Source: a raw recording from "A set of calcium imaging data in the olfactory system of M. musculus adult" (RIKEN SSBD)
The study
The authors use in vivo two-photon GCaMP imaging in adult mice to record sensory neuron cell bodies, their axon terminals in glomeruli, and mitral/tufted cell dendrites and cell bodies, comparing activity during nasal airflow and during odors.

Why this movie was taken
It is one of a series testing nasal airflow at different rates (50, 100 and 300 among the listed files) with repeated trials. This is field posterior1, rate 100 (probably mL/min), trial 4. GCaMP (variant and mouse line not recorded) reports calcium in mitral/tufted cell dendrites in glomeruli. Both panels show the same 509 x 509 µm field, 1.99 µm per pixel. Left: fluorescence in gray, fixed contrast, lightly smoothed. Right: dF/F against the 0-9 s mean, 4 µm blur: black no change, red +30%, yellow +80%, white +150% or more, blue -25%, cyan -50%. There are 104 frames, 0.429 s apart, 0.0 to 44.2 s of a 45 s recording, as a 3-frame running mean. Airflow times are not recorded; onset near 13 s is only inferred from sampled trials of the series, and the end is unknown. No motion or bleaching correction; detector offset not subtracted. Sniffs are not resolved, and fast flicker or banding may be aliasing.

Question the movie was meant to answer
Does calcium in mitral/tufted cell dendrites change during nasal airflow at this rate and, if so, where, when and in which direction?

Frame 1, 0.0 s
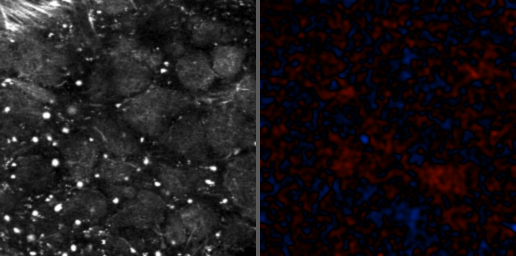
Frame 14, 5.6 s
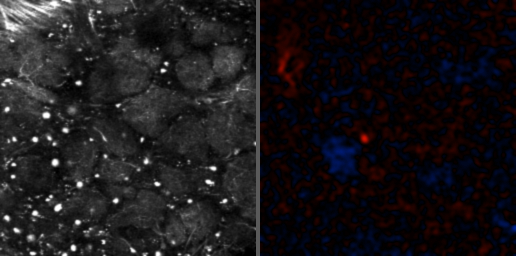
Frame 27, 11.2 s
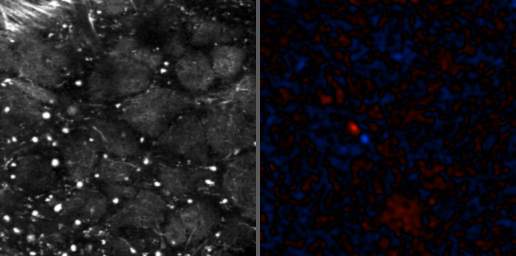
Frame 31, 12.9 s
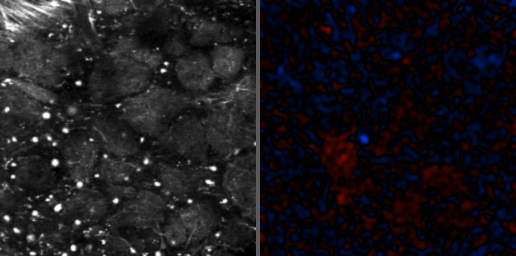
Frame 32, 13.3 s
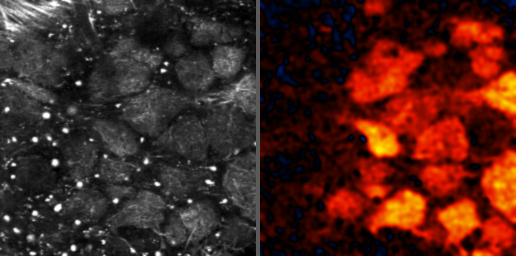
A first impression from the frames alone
A spontaneously active tuft is silenced during the drive and becomes active again afterward. Seen: this territory dips at 3.4, 5.6 and 9.9 s, is slightly raised at 12.9 s, lies below baseline through most of the response, and is raised again intermittently from 27 s (clear at 35-39 s, 44.2 s). The strongest responders show little such fluctuation before or after. Known: breathing can drive mitral/tufted activity, and reduced glutamate input can appear as suppression. Inference: the imposed drive may replace or desynchronise a tonic breathing-linked input in some glomeruli, so the dip would be lost spontaneous input rather than active lateral inhibition. This links the baseline, drive and late periods, which the notes treat separately. The lower tuft also fluctuates at rest but is strongly driven, so the division is not absolute.

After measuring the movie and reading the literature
One glomerulus dims during airflow, then rises
In one area of a mouse olfactory bulb, a glomerulus whose calcium wavers at rest stayed below its resting level during nasal airflow in 5 of 6 recordings and rose above it afterward, but these recordings cannot show whether it lost input or was inhibited.

The mechanism could not be tested: there is no breathing trace, no imaging of sensory terminals and no block of inhibition. What follows is a description of one glomerulus in one field.

The event is real. Beside the strongly driven tapering tuft, a roughly 70 um glomerulus wavers at rest, dipping 8-10% three times and standing at +13% at 12.9 s. Two interleaved pixel sets share this fluctuation. During the drive it averages -8%, then about +11% from 27 s. The same dip and rise occur in 5 of 6 recordings: all four at rate 100 (-7 to -8%, then +7 to +12%) and the one at 300 (-26%, then +23%). At rate 50 it dips only briefly. The effect survives a smaller region and subtraction of a surrounding ring, and bright puncta are stable.

Processing could not easily create it. The 4 um blur spreads light far less than the glomerulus's width, and the traces come from the gray panel rather than the dF/F display. The 3-frame mean and 2.3 Hz sampling could alias breathing into the resting fluctuation. Optical scatter explains most of the early positive and part of the later rise. Scatter from bright neighbours would hide a dip, not make one, except where a ring is subtracted.

"Silenced" goes too far. At rate 100 the raw level is near the resting troughs, and only 27-53% of drive frames fall below them. Fluctuation shrinks in 5 of 6 trials; trial 100_1 goes against this. In the main movie the level comes back but the fluctuation does not.

Does liveliness at rest predict suppression? There is no rank relation in any of six trials across 18 hand-drawn territories, and one equally lively glomerulus is driven at rates 100 and 300. Yet the few glomeruli that fall do tend to fluctuate more (AUC 0.51-0.97, 2-6 such glomeruli per trial). The sample cannot decide.

Two other glomeruli also fall below rest, in 6 of 6 and 5 of 6 recordings, but they do not deepen at 300. This counts against simple inhibition growing with field drive, and limits any flow-rate trend to the first glomerulus, with one trial at each end.

Published work supports both causes. Mitral/tufted calcium suppression nearly always came with less glutamate (PMC8059884). Suppression grew with others' excitation (PMC11908152). Blocking the nerve left spontaneous firing unchanged in rats (PMC3166066). The nearest opened paper already shows that odourless airflow changes ongoing mitral firing (PMC3027679); only this repeated glomerular example is added. The probable source, Iwata et al. 2017, could not be read.

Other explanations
1. Lost tonic or breathing-linked input (reader's idea), about 35%.
For: fluctuation shrinks in 5 of 6 trials; the rate-100 level sits near resting troughs; M/T calcium suppression was nearly always accompanied by a glutamate fall in PMC8059884; glomeruli falling more than 3% tend to fluctuate more at rest (AUC 0.67, 0.78, 0.51, 0.97, 0.89, 0.74 over six trials, but only 2-6 such glomeruli per trial).
Against: resting SD does not rank-predict response in any of 6 trials (raw SD rho -0.10 to -0.35, all p >= 0.16; split-pixel SD the same; cross-trial rho -0.27, p 0.27), and without A rho is -0.25 to +0.02. F fluctuates as much and is driven. The 300 level is far below resting troughs. Nerve block did not change spontaneous bulb firing in rat (PMC3166066).

2. Inhibition from driven glomeruli, about 30%.
For: at 300 A falls as neighbours brighten; ring-subtracted, it is deepest early at 100 (-11 to -17% within about 2 s, at the peak of the field response), though scattered light in the ring could produce this.
Against: median drive over 18 territories rises from about 9% at 100 to 66% at 300, yet B and C do not deepen; E, also beside driven tufts, falls only at 300 (-6%).

3. Focus shift, motion, bleaching, display: under 5% for the dip. Part of the post-rise is field-wide (ring +4 to +7% at 100, +12.5% at 300).

4. Resting fluctuation is aliased breathing: not excluded at 2.3 Hz with a 3-frame mean. It would undercut 'spontaneously active' but not the dip.

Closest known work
Nearest opened: PMC3027679, rat mitral units with deodorised nasal airflow. 12 of 45 were air-sensitive, and flow rate changed spontaneous patterns, including a suppressive synchronised class. Same: odourless airflow alters ongoing mitral activity. Differs: rat spikes, breathing-patterned flow. Left as new: a repeated dip and after-rise in one mouse glomerulus.

PMC8059884 (opened): pure glutamate suppression in 7.2% of glomerulus-odorant pairs; M/T calcium suppression nearly always accompanied by a glutamate fall. Differs: odorants.

PMC11908152 (opened): M/T glomeruli in awake mice; more excitation, more suppression in subsets. Differs: odour.

PMC3166066 (opened): rat bulb spontaneous firing unchanged by nerve block. Differs: no airflow response or imaging.

PMC7378796 (opened): sniff-locking in mouse bulb, cites Iwata 2017. Differs: no such dip in the passages read.

Iwata et al. 2017: not opened.

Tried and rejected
- Drift, focus, puncta change, pixel noise as cause of the dip: rejected.
- ROI choice and surround light: the dip survives in 5 of 6.
- 'Silenced': not shown.
- Rank relation of resting variance to response: none in 6 of 6 trials. The two-group comparison leans toward the reader's idea (AUC 0.51-0.97) but has too few suppressed glomeruli, so the rule is neither supported nor refuted.
- Resting variance versus post-rise: cross-trial rho 0.63, p 0.005, but significant in only 1 of 6 single trials and chosen after the fact; not claimed.
- Flow grading as a general property: rejected, B and C do not show it.
- A fixed recovery delay: rejected. A's half-recovery relative to the tuft's half-decay varies from -1.7 to +2.6 s.
- Limits: hand-placed ellipses, one field, 8-bit processed video.
- Changed since the first version: 'rule fails' softened, flow-grading claim narrowed, estimate of field-wide post-rise reduced.

